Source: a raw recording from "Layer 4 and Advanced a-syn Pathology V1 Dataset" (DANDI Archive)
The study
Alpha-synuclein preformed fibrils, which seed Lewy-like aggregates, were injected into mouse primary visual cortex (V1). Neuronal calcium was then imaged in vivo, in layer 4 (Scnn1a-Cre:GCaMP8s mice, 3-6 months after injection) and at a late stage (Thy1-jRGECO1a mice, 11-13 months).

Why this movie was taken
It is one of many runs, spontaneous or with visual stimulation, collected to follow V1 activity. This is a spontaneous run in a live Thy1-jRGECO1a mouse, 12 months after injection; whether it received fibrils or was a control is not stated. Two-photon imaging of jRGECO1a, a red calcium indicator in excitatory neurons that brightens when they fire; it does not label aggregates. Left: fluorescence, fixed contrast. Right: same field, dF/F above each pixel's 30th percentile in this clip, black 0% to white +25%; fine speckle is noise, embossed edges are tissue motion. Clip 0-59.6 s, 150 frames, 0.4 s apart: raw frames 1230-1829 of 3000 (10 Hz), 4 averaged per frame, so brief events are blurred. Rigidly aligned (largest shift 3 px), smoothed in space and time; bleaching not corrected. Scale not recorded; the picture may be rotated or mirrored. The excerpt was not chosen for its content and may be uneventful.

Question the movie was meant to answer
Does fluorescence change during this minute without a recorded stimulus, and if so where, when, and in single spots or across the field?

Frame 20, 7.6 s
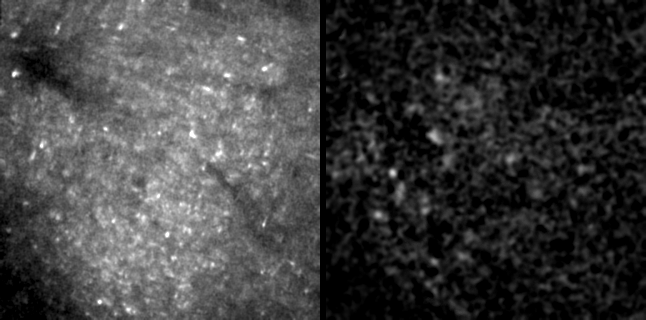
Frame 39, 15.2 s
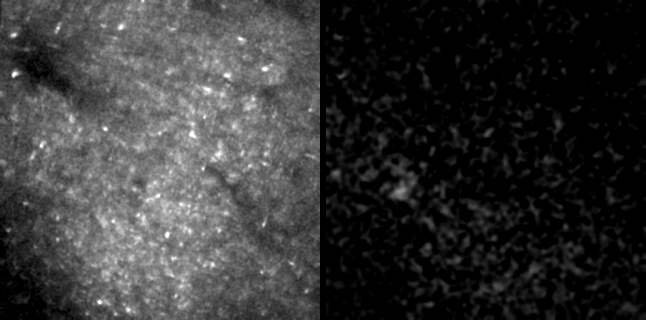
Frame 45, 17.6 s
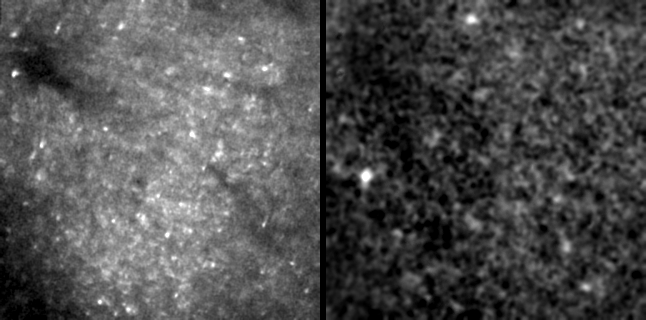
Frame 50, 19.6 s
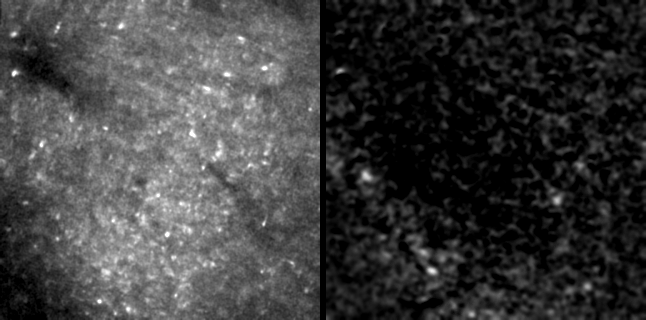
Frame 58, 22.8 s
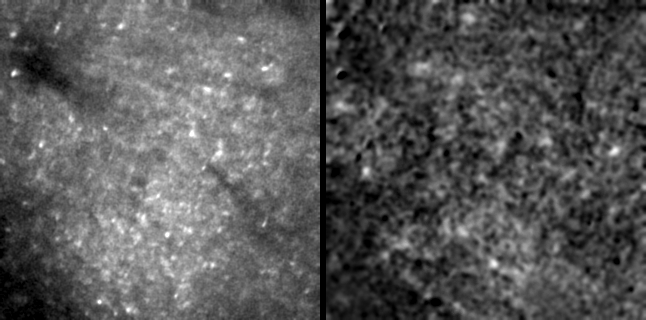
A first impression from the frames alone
A second recurrent burster beside the first, partly taking turns with it. Seen: the sites called the far end of the oblique streak (19.6 s), the brightest of the group (35.6 s), the oval (38.4-39.6 s), the elongated site (47.2-47.6 s) and the middle of the trio (53.6-54.8 s) appear to be one position. A compact signal at 4.8 s also falls there. Its activity precedes lower-edge bursts at about 6.0, 20.4 and 48.4 s, and it fires during that site's longest silence, about 31-41 s. The order reverses near 53 s. Inference: two neighbouring cells or branches may share drive while one dominates at a time, for example through local inhibition. Common input with variable delay, or chance, could also explain it.

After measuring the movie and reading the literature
Two neighbouring flashing spots, turn-taking unproven
Two nearby places in a mouse's visual cortex flash repeatedly, one of them really being two spots side by side, and although the neighbours tend slightly to avoid each other, one minute of recording is too little to tell this from chance.

The reader saw a second recurrent burster above the lower-edge one and suggested that they partly take turns. What could not be tested comes first: the clip is one minute, with no 10 Hz trace, z-stack, behaviour or perturbation, so cell identity and mechanism stay open.

The upper site is real and single. Six of six listed flashes fall within about 2 px of (106,271), with a seventh at 24 s. Peaks are 13-36%, whereas 80 quiet spots gave almost none. Residual tissue motion is at most 0.6 px.

The partner was misread. The lower-edge burster is two spots 8-9 px apart along an oblique stroke. B makes the large bursts near 1.6, 27 and 42 s; B2 makes the 20.8 s burst and contributes to the start of the one at 6.0 s. The stated order is in the pixels, but B follows A within 2.8 s in 6 of 7 cases against 4.85 expected (P 0.32). B2 follows in 4 of 7 (P 0.013, uncorrected). B's long silence contains small rises at 35.6 and 38.4 s, together with A.

Turn-taking is undecided. The A-B correlation is always negative, from -0.14 (P 0.18) without neuropil subtraction to -0.31 (P 0.007) with full subtraction. In favour of opposition: A-B ranks 5th to 10th most negative of 153 pairs, is the lowest of 32 close pairs at three of four weights, survives removal of field-wide activity, and holds in both halves. Against: 4-8 of 121 distant pairs are as negative; no B peak falls within 0.4 s of 7 A events, but 1.8 were expected (P 0.13), and within 0.8 s it is 3 of 7 against 3.0; A-B2 shows nothing (r 0.02); and the pair was picked after viewing.

Processing could contribute. Averaging four frames and smoothing over neighbours blurs order below about 1 s; local subtraction pushes pair correlations downwards (median 0.13 to -0.01); the one-minute excerpt may contain a chance run. These cannot create the repeated positions.

The best account is separate neurites or small cells firing spontaneously, with a mild opposition that may be chance. Sibling tuft branches correlate at about 0.92 (PMC6974354), so A and B are unlikely to be one neuron; near-zero V1 pair correlations are ordinary (PMC4338011). The pair could not be followed in other clips. Nothing here bears on fibrils, since this mouse's treatment is not stated.

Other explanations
(1) Clip-wide state switching that favours different sites at different moments: about 12%. For: 16 of 121 distant pairs with P <= 0.05 at full subtraction, about 6 expected. Against: 2 of 121 without subtraction, so subtraction itself may create it; no behavioural record.
(2) Specific local opposition between A and B, for example inhibition: about 10%. For: rank and sign as above. Against: fragile P, absent for B2, no perturbation.
(3) Shared drive with A leading by about 1-1.5 s: about 5%. For: three leads; B2 follows 4 of 7, P 0.013 uncorrected. Against: A-B P 0.32, reversal near 53 s; B2 may contain spill-over from B.
(4) A and B branches of one neuron: about 5%. Sibling tuft branches correlate at 0.92 (PMC6974354), A-B is negative. B and B2 lie on one oblique stroke and r is 0.31, so they may belong together, though they also fire apart.
(5) Motion or display artefact: under 3% for the events.

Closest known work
Nearest, opened: PMC4338011 (passages): spontaneous mouse V1 calcium correlations average r 0.023 awake, slightly higher for closer pairs. Same: near-zero spontaneous pair correlations. Differs: many somata, no singled-out pair.
PMC6974354 (passages): sibling V1 layer 5 tuft branches r 0.92, branch-specific events about 3%. Same: dendritic calcium in V1; differs: identified neurons.
PMC7604497 (passages): theory of feature-specific suppression among V1 excitatory neurons, citing Chettih and Harvey 2019 (PMC6682407, not in the open collection). Same idea as the inhibition reading; differs in relying on causal perturbation.
PMC8643497 (passages): striatal fibrils, S1 pair correlations unchanged when stationary and raised during whisking. Differs: area and sign.
PMC6181368 (passages): Thy1-jRGECO1a lines; no pair analysis in the passages read.
Left as new: only this particular pair, which is an instance and not a finding.

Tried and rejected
Motion and noise as the source of the events. Exclusion across three ROI sizes, several neuropil weights, detrending, circular shift, phase randomisation, halves and ranks: below 0.05 only with weight 0.7 or more plus detrending. My earlier statement that the opposition is no more marked than in other pairs was too strong and is withdrawn: A-B ranks among the most negative. B as an oscillator: autocorrelation only 0.13 at 5.2 s, interval CV 0.41. Registration of same-mouse clips failed. A first motion script crashed.

